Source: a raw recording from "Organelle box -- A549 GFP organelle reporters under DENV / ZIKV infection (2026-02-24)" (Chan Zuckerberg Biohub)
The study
Live A549 human lung adenocarcinoma cells, each well carrying one GFP-tagged organelle marker, were imaged in 3D every 6 h on a spinning-disk confocal, either uninfected (two replicate wells) or after addition of dengue or Zika virus. The collection lets each organelle marker be compared across these conditions.

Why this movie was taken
It is one of 9 Zika-well fields (well D4) with this marker, not chosen for what it shows, so it may be uneventful. Left: GFP-tagged ATG101, a marker for autophagosome formation sites, as a maximum projection that may not span the whole cell depth (gamma 0.7, fixed contrast; the brightest parts can saturate). Right: label-free phase, one plane. No channel reports which cells are infected. There are 4 frames, at 0, 6, 12 and 18 h after the first frame; filming began a few hours after virus addition, exact delay and dose not given. Scale 0.352 µm per pixel, so each panel is about 210 µm wide. Cells can move, divide or detach unseen between frames. Bleaching, drift and focus are uncorrected. Fields of one well may overlap and are not independent replicates.

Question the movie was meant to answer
In a well given Zika virus, do the amount and distribution of the ATG101 signal, and the shape and number of the cells, change over 18 h, and do they differ from uninfected or dengue wells?

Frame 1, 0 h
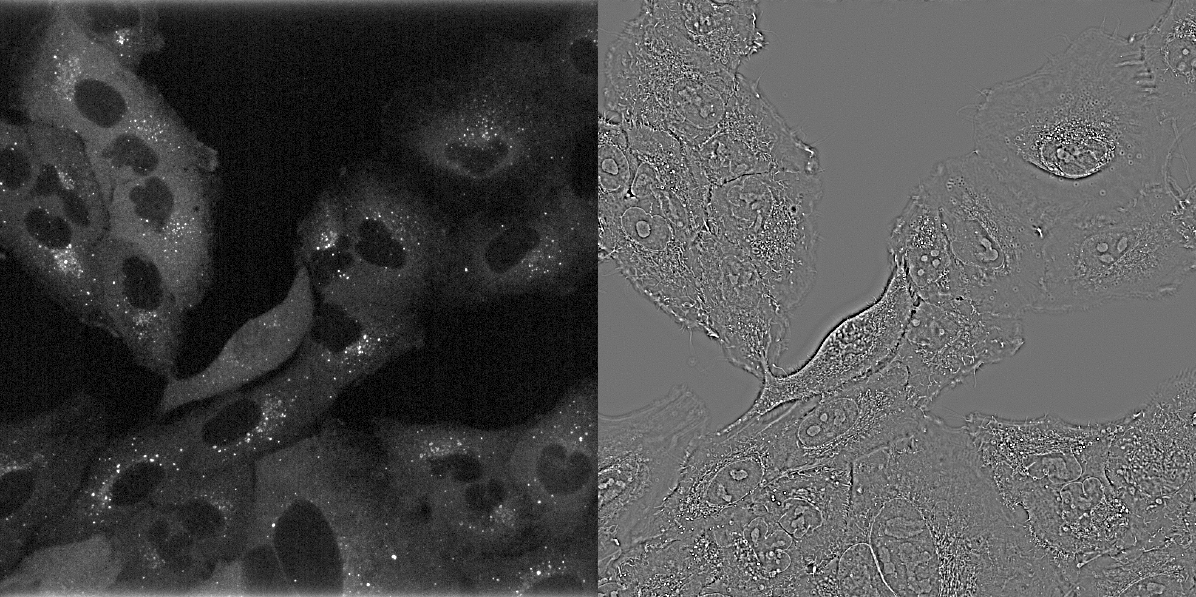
These A549 lung epithelial cells carry GFP-ATG101, a subunit of the ULK1 complex (with ULK1, ATG13 and FIP200) that starts autophagosome formation. In other work, active mTORC1 restrains this complex, leaving much of it in the cytosol; starvation or stress lets it gather at ER-associated sites, usually for minutes. Zika replicates on remodelled ER membranes, and its NS4A and NS4B proteins have been reported to dampen Akt-mTOR signalling in other cells. The experiment therefore asks whether the balance between cytosolic and punctate ATG101 shifts, and whether the cells survive. Frames 6 h apart sample this balance but cannot follow single initiation events.

At this point most ATG101 is diffuse in the cytoplasm and largely excluded from nuclei, with puncta scattered and often clustered beside the nucleus. Some puncta are probably initiation sites, but overexpressed aggregates or lysosomal autofluorescence could contribute. Cytosolic level varies between cells, and one spindle-shaped cell is nearly uniform with few puncta, its thickness perhaps masking the nucleus in projection. Most cells are flat and spread in islands, several with lobed or closely grouped nuclei, and show no obvious large vacuoles or widespread rounding. Virus was added hours earlier, so this is not a pre-infection baseline, and infected cells cannot be identified.

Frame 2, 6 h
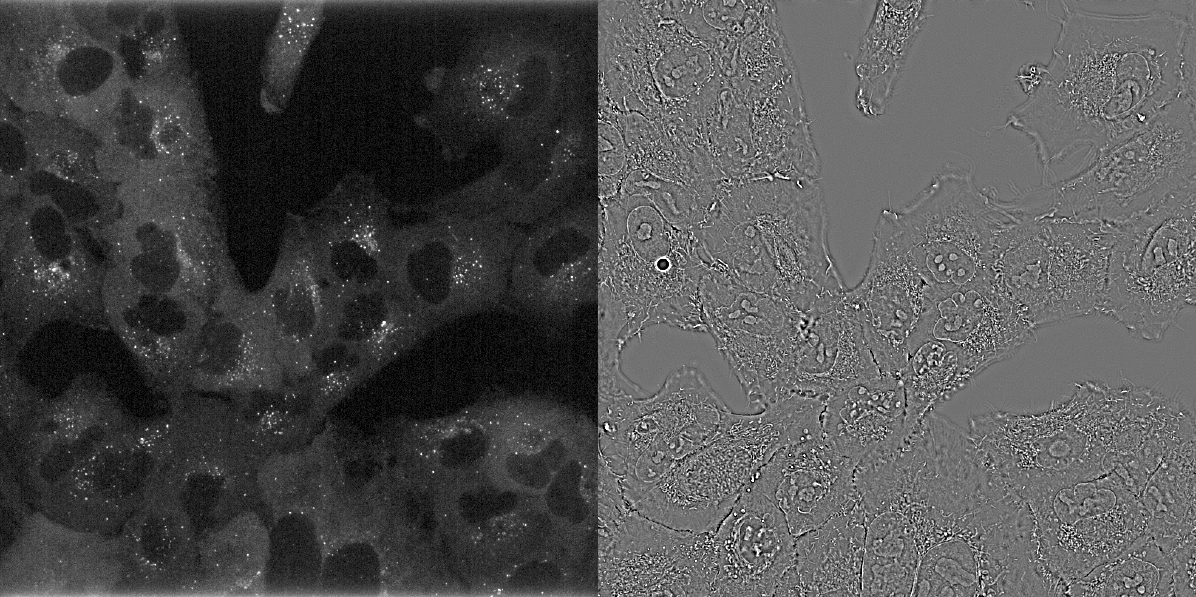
The islands are still growing together: spread cells now bridge the gap between the left and central islands where the spindle-shaped cell lay. That cell may have flattened, divided or moved away; 6 h is too long to tell. Near the top edge, another elongated cell has appeared with a bright cytosol and many puncta. Most cells remain attached and well spread, so there is no widespread cytopathic effect.

ATG101 remains mainly cytosolic, with puncta concentrated beside nuclei, so its overall balance has not clearly shifted. Some cytoplasm looks slightly dimmer, but spreading, bleaching or focus could explain that. In one left-island cell, a round body about 4 µm across excludes ATG101 beside the brightest puncta cluster and is strongly refractile in phase, probably a vacuole, large lipid droplet or engulfed material. Nearby, puncta encircle a small dark area, perhaps a nuclear lobe or micronucleus. Neither identifies infection: Zika can cause vacuolation in other cells, but isolated inclusions also occur in uninfected cells.

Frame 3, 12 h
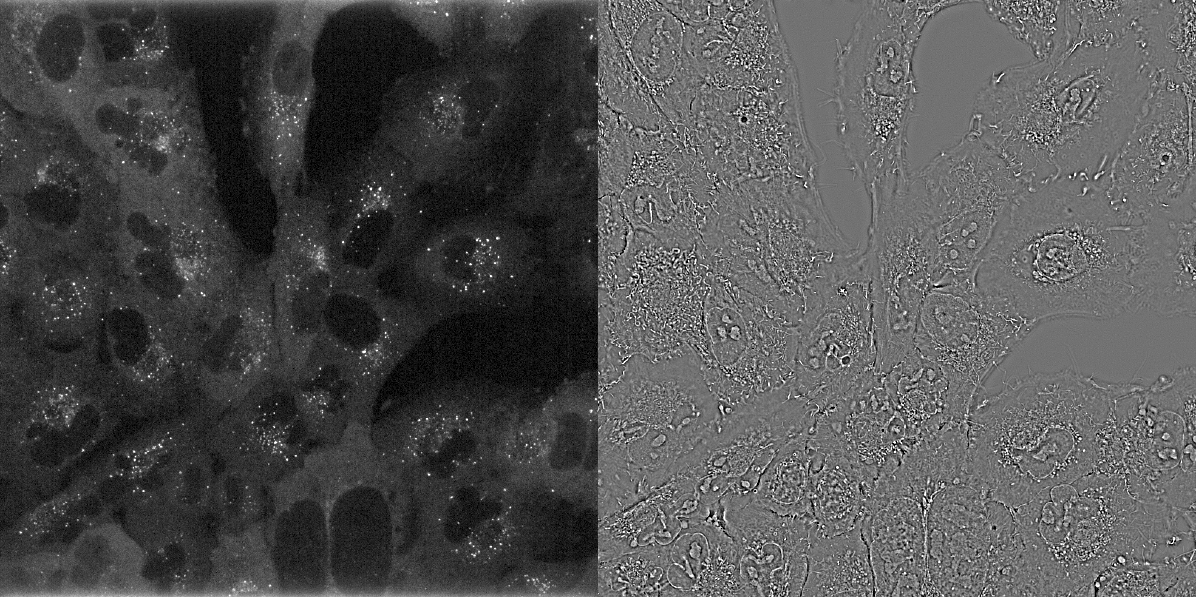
The A549 cells keep migrating and filling gaps. The elongated cell at the top has moved farther into view, exposing its nucleus, and its tapering lower end now reaches the central island. Spreading cells have closed the lower-left gap with thin, ATG101-containing cytoplasm, and the right-hand gap has shrunk by about a fifth. This continued motility and adhesion argues against widespread cytopathic effect, although the loss of a few cells could be missed.

ATG101 keeps its cytosolic pool and perinuclear puncta. Cells differ more than the field changes: in one thinly spread cell on the right, large, discrete puncta curve around one side of the nucleus against dim cytosol. This could reflect more persistent initiation sites or aggregates, but its thin cytoplasm also makes puncta stand out, and its identity at 6 h is uncertain.

The large refractile inclusion is no longer recognizable; it may have moved out of the phase plane or been lost. Smaller dark bodies now show in other cells, one of them beside a puncta cluster in the left island. Similar bodies occur in uninfected wells, and several other rounded shapes in phase match lobed nuclei, so none of these establishes Zika-induced vacuolation.

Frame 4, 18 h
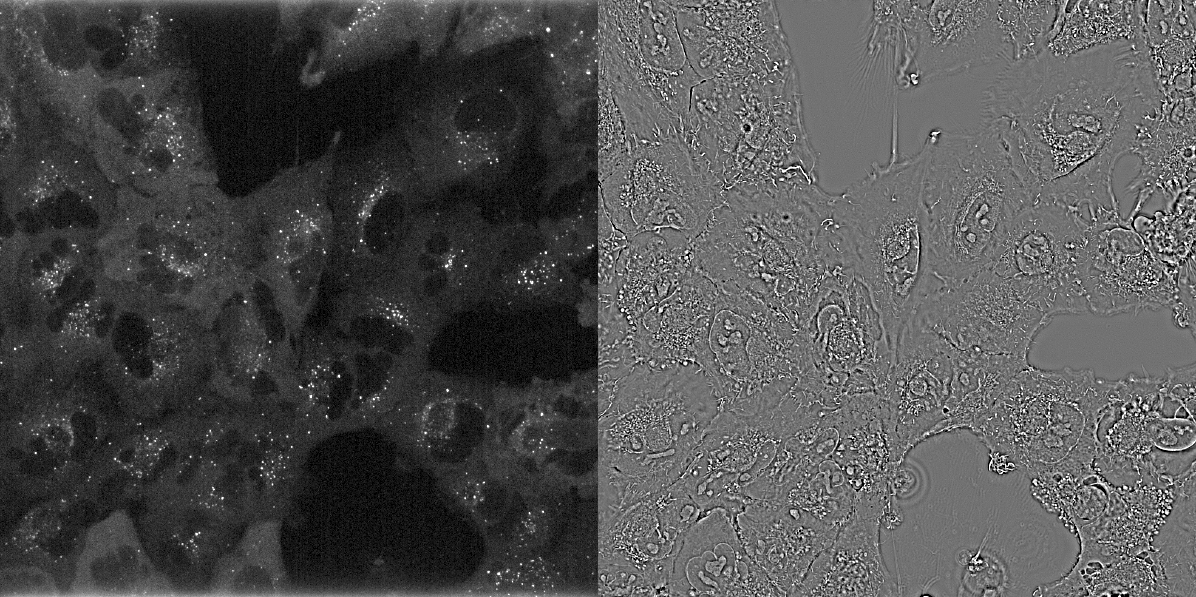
The A549 sheet is now opening in places as well as closing. At the bottom, the two very large, abutting nuclei and their puncta-poor cytoplasm are gone, leaving a gap about 70 µm wide. They may have belonged to one giant binucleate cell, since no clear border divided the cytosol above them, or to two neighbours. Refractile clumps and out-of-focus round bodies in the gap favour death or detachment over crawling away.

Cells on the right side have also changed: several are contracted and granular with beaded edges, and one at the edge of view has become a rough, rounded-up mass. Beside some of them lie clear, sharply bounded compartments several micrometres across, either vacuoles or spaces opened between retracting cells. This is the first clear cluster of damage-like change, but Zika, spontaneous death and mechanical pulling all remain possible. Elsewhere cells still spread, and the right-hand gap has narrowed by about a third.

The elongated cell has probably withdrawn upward: a cell with similarly bright cytosol and many puncta sits at the top edge, trailing a fan of retraction fibres, one still tied to the central island. The triangular island cell below probably belonged to the island already.

ATG101 shows no large field-wide shift from cytosol to puncta. Large puncta still crowd one side of a nucleus on the right, though neither that cell nor its puncta can be followed for certain. Aggregates or lysosomal signal remain possible.

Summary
ATG101 helps the ULK1 complex start autophagosome formation. In other work, mTORC1 restrains this complex, while starvation or stress lets it gather at ER-associated sites. At 0 h, these A549 cells held most GFP-ATG101 in the cytosol, with puncta often clustered beside the nucleus. By 6 h, spreading and migrating cells had joined the left and central islands. By 12 h, they had closed the lower-left gap, and an elongated cell reached the central island from above. By 18 h, that cell had probably withdrawn upward, leaving a fan of retraction fibres and one fibre tied to the island, while neighbours narrowed the right-hand gap. Meanwhile, one giant binucleate cell or two large-nucleus neighbours at the bottom had disappeared, leaving a gap about 70 µm wide with refractile remnants, and several cells on the right had contracted, with beaded edges and clear compartments. ATG101 kept the same broad balance throughout: a cytosolic pool plus perinuclear puncta.

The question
Partly. In this field, puncta hold about 11% of the cellular ATG101 signal at 0 h and 13% at 18 h, with almost unchanged median cytosol, so there is no large shift. Set beside companion fields, holding steady may itself be a difference: a second field of the same Zika well stays near 10-11% and a dengue field goes from 10 to 9%, whereas three uninfected fields from two wells fall from 11 to 7-8%, losing roughly a quarter to a half of their bright puncta per cell area. Puncta width is stable, so focus alone is unlikely to explain this. Yet all the Zika data come from one well, and cell density, expression or nutrients could differ between wells. Cell shape changes mainly through spreading until 12 h; local loss, contraction and rounding appear at 18 h. In A549 cells given Zika elsewhere, the sheet's electrical impedance began to fall as cells rounded about 24 h after infection, later at lower dose (PMC9431523), so an early effect is plausible. However, openings and contracted cells also occur in uninfected fields, and beaded cells in the dengue field. Without an infection marker, nothing can be attributed to Zika. Net cell number cannot be judged reliably because cells enter, leave and may divide between frames. All wells with infection staining are needed.

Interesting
1. The giant nuclei at the bottom, each about 20 µm wide and running out of view, sat in puncta-poor cytoplasm from 0 to 12 h, then were gone by 18 h. Large, possibly polyploid cells may be fragile, or infection or tension may have removed them. The disappearance is clear, its cause unknown. Imaging every 10 min with a death dye, DNA content measurement and later viral-antigen staining would help.

2. Several right-side cells at 18 h are beaded and contracted, with clear compartments beside them. A second Zika field shows a cell with clustered, chamber-like vacuoles at the same time; Zika is reported to cause ER-derived vacuoles before paraptosis-like death (PMC6971992). Here they could instead be spaces between retracting cells. An ER marker, a membrane dye and viral-antigen staining would separate these.

3. Some cells keep a bright, fairly even cytosol with few puncta (the spindle-shaped cell at 0 h, lower-left cells at 18 h), while thinly spread cells show large puncta beside the nucleus. This could reflect expression level, thickness or mTORC1 activity. Thickness-corrected 3D imaging, FIP200 and LAMP1 co-staining, and mTOR inhibition would help. Lobed or grouped nuclei are present from 0 h here and also in uninfected fields, so they are probably a trait of these cells.

